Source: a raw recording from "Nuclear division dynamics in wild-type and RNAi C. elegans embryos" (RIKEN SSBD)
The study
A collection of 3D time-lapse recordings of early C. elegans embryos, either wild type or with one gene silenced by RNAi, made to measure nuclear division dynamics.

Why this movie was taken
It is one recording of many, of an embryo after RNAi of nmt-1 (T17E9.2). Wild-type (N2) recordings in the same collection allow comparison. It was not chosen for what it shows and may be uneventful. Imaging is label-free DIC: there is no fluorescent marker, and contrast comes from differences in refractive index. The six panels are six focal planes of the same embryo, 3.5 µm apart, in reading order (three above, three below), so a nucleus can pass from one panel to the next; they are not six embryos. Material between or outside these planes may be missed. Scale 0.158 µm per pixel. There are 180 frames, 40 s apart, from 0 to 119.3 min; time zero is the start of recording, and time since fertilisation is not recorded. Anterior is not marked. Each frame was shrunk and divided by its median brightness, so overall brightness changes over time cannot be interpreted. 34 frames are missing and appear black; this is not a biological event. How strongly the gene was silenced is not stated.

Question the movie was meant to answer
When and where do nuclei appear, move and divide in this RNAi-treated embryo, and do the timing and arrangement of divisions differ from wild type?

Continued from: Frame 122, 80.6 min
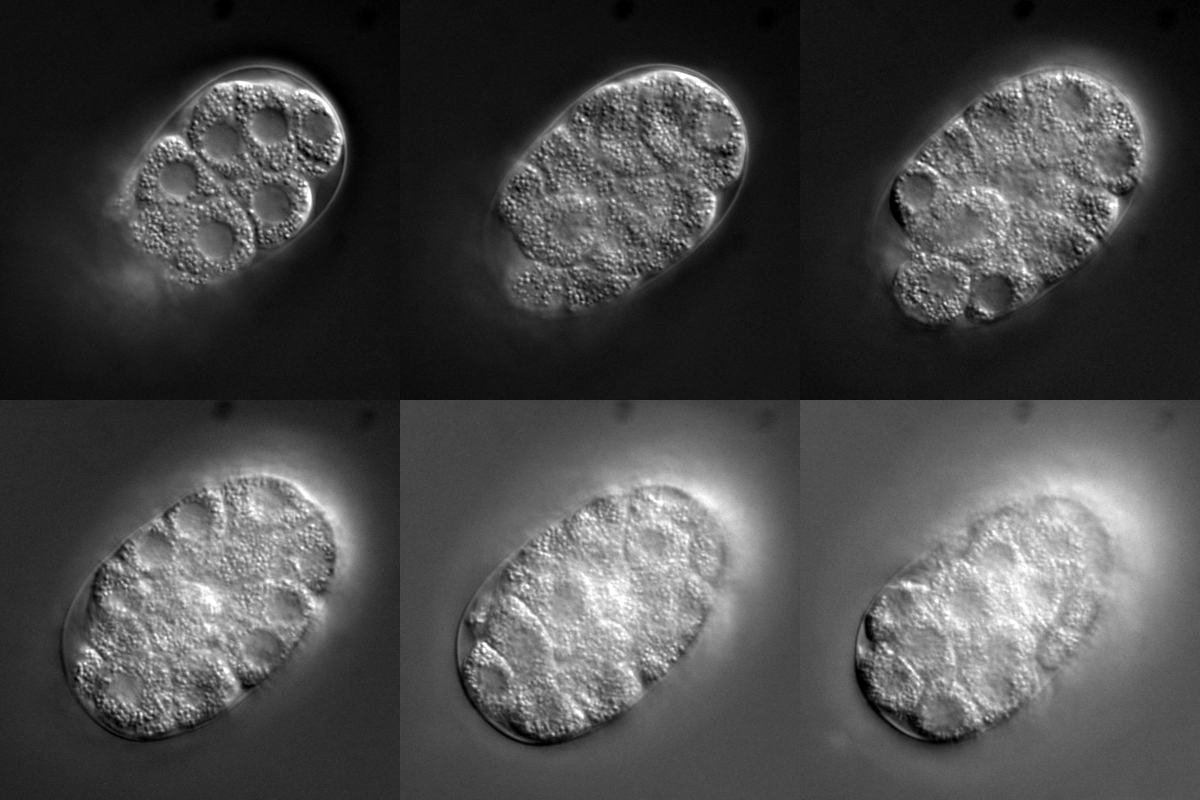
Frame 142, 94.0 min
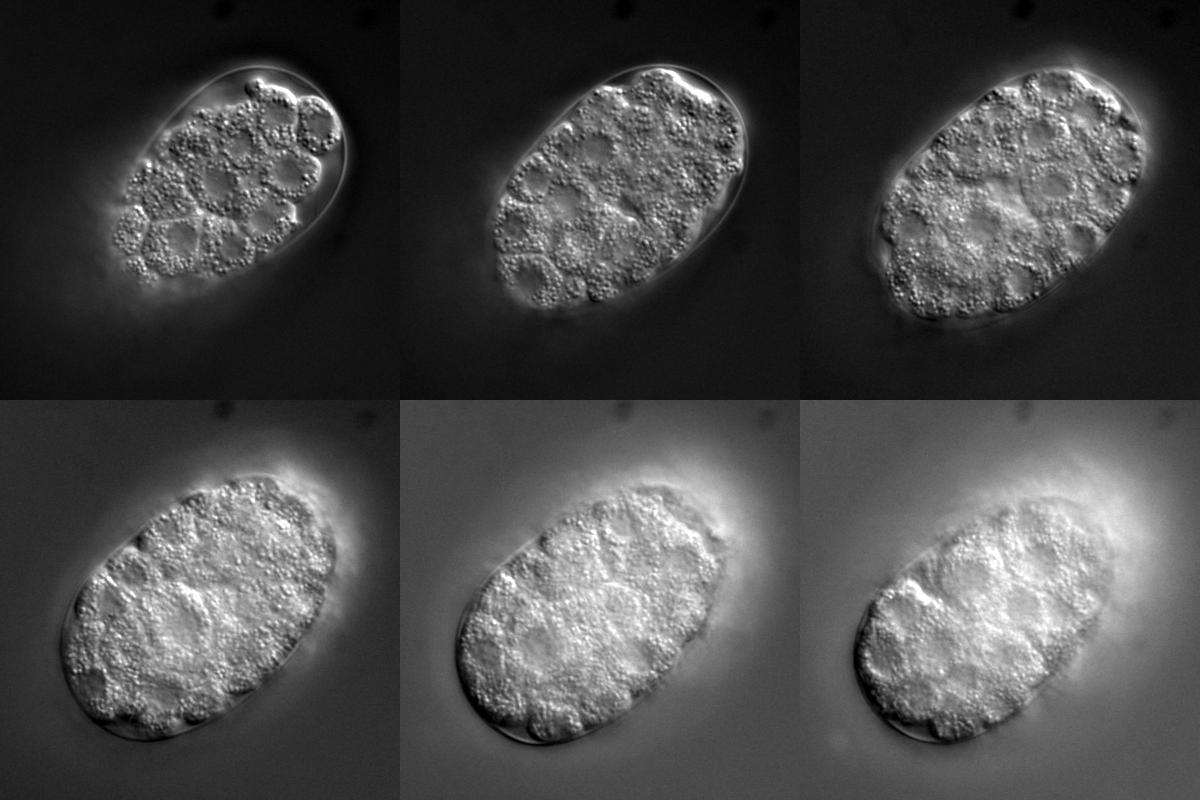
The AB lineage has now gone through another near-synchronous mitosis, probably taking its sixteen cells toward thirty-two. Shallow nuclei stay large and crisp through 85.3 min and most of them at 87.3 min. By 89.3 min several have blurred or stretched as their envelopes probably break down, and by 92.0–94.0 min smaller cells with smaller re-forming nuclei replace them. Cleavage without growth reduces cell size. This comes about 25 minutes after the previous AB division, against about 16 before. In four wild-type recordings of this collection the same cycles last about 24–28 and 17–19 minutes, so the jump is normal.

The probable C daughters divided first. The central one's pale zone stretches at 81.3 min, and at the posterior a rounded cell occupies a shallower plane by 82.6 min, with a clear nucleus by 85.3 min.

A deep cell is probably moving inside. Its nucleus, in the deepest plane until 79.3 min, is clearest in the fifth plane at 80.6–90.0 min, in the fourth by 91.3 min, and reaches into the third at 94.0 min, about 7–10 µm inward. E daughters ingress from the ventral surface at the 26-cell stage in wild type [PMC3583717]. The start near 24–26 cells and an intact nucleus since the 60s fit a long-cycling E daughter, but neighbours could also push it.

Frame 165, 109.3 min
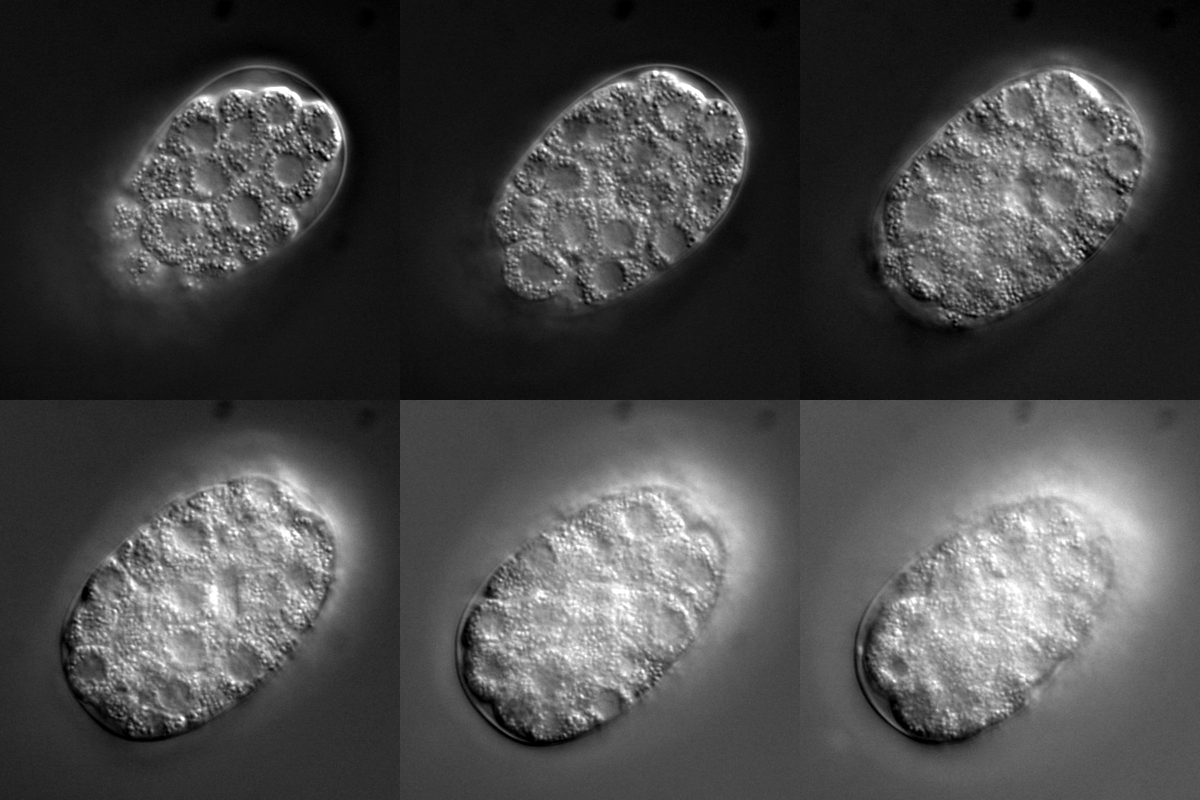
The AB cells have stayed in interphase since their last mitosis. The small nuclei that were re-forming at 94.0 min are round by 101.3 min, and most shallow ones are still distinct at 109.3 min, about 17 minutes after division. The previous AB cycle was longer still, so this pause is not evidence of arrest.

The deep lineages keep their own schedule. The nucleus that moved inward is still clear in the third and fourth planes at 95.3 min but is gone by 96.6 min, so that cell has probably entered mitosis. This is about 40 minutes after E divided, matching the 40–42 minute cycle of wild-type E daughters [PMC4152275], which strengthens the view that an E daughter had been moving inside. Large clear nuclei in the deepest posterior cells at 96.6 min also give way to smaller or blurred clearings by 101.3 min, and smaller rounded cells bulge there by 104.0 min. Division is likely, but I cannot name these cells.

The central slit, first seen near 70 min, is conspicuous again in the third plane by 96.6 min and spans the middle planes at 101.3 min. By 106.6–109.3 min it is mainly in the fourth. It is probably the small fluid-filled blastocoel, reshaped as cells move and divide around it. No surface membrane was seen closing over the moving cell, so ingression is likely rather than proven. No clear defect is visible.

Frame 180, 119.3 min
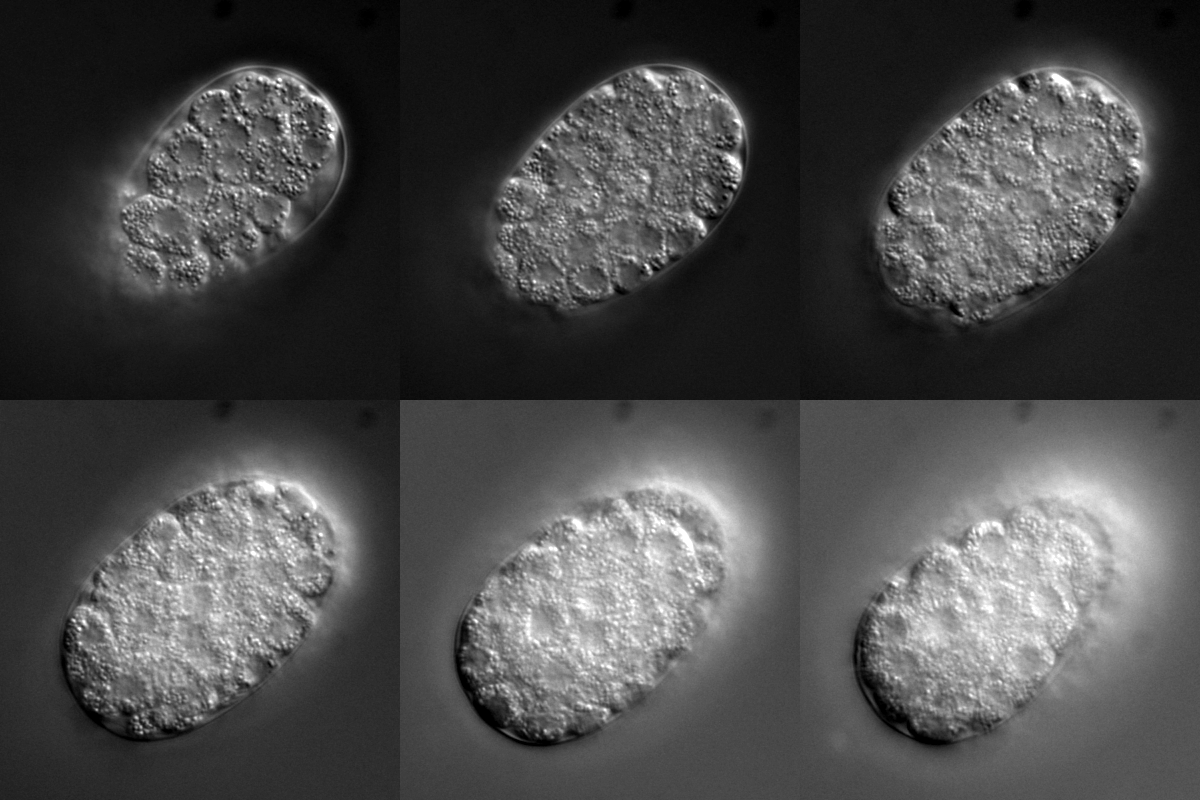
The AB lineage has probably gone through another near-synchronous mitosis, taking it from about 32 cells toward 64. Many superficial nuclei are still crisp at 112.6 min. By 116.0 min several have blurred as their envelopes probably broke down, and at 117.3 min clefts scallop the flanks as cells round and furrow. By 119.3 min smaller cells, some with small re-forming nuclei, line much of the surface. This comes about 27 minutes after the last AB division, as in the two wild-type recordings of this collection in which this wave could be timed.

A larger shallow cell at the posterior keeps a clear nucleus, so non-AB lineages, perhaps C, probably still cycle separately.

The central slit returned to the third plane at 112.6–116.0 min, so its earlier shallow closure was not lasting. By 119.3 min it is indistinct; cells may have closed around it as internalisation continues, but no further cell was followed inward.

Division order, early asymmetry and the AB rhythm therefore all looked near normal. Weak silencing, or little need for new NMT-1 this early, could explain that.

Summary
The *C. elegans* embryo cleaves a fixed volume inside its shell, with lineage-specific clocks and spindle positions giving cells different sizes and neighbours. The zygote relaxed its pseudocleavage furrow by 0.7 min, centred its probable pronuclei by 2.7 min, and cleaved unequally at 6.7–8.0 min into AB and smaller P1. AB led into cytokinesis at about 21 min and P1 followed near 23 min, making four cells in a diamond. ABa furrowed at 34.0 min with ABp close behind, then EMS near 38 min and P2 near 42 min, reaching eight cells.

AB descendants divided in near-synchronous waves around 49, 65, 90 and 117 min, while MS, E and C kept separate schedules. Nuclei repeatedly enlarged, lost their outlines as envelopes probably broke down, and re-formed smaller. A central slit, probably the blastocoel, was visible by about 70 min. From about 80 min a deep nucleus moved some 7–10 µm inward and was lost by 96.6 min, probably an E daughter ingressing and then dividing. Small cells line the surface at 119.3 min. Division order and early asymmetry suggest that polarity and spindle-pulling machinery largely survived silencing.

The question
The movie answers most of it for the early divisions. It shows clearly when and where early nuclei clear, move and divide: the pronuclear clearing at 0.0 min, unequal daughters at 12.0 min, the four-cell diamond at 23.3 min and the eight-cell arrangement at 42.7 min. AB, EMS, P2 order and unequal P-lineage cleavages resemble wild type. After about 60 min, crowding, 3.5 µm plane spacing and missing frames leave many MS, E and P-lineage nuclei unassigned, and later cell counts are inferred.

AB timing does not differ detectably from wild type. Timed from bursts of cell movement, the AB wave near 90 min comes about 83 min after first cleavage here and about 81–92 min after it in four N2 recordings of the same collection. One embryo cannot exclude a small difference, and non-AB timing was not compared with those recordings. The normal look could mean weak silencing, persisting maternal protein or little early need for NMT-1. Deleting nmt-1 causes maternal-effect larval lethality, and RNAi causes growth defects or larval arrest [PMC4154664], which fits a requirement that shows mainly later.

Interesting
1. AB cycles last about 13–17 min through the 65 min wave, then jump to about 25–27 min. The four N2 embryos make the same jump, from about 17–19 to 24–28 min, so it is part of the normal programme rather than an effect of silencing. In wild type the added time is in intermitotic phase, not mitosis, and grows as cells get smaller [PMC4309120]. Histone and PCNA reporters would show whether that holds after silencing.

2. C, once born, spreads over the shallow posterior by 45.3 min, and an ABa daughter lengthens its contact with C by 48.0 min. This could be active cortical flow or passive packing. I am confident of the movement, not the mechanism. Myosin and membrane reporters, with embryos freed from the shell, would test it.

3. One nucleus stays in the deepest plane until about 79 min, then climbs steadily to the embryo's middle by 95 min. Its start near the 26-cell stage and its loss about 40 min after E divided fit an E daughter, whose wild-type cycle is 40–42 min [PMC4152275]. The movement is fairly secure; the identity is probable, and being pushed by neighbours is not excluded. A membrane marker with an E-lineage reporter and finer focal steps would show whether other cells close over it.

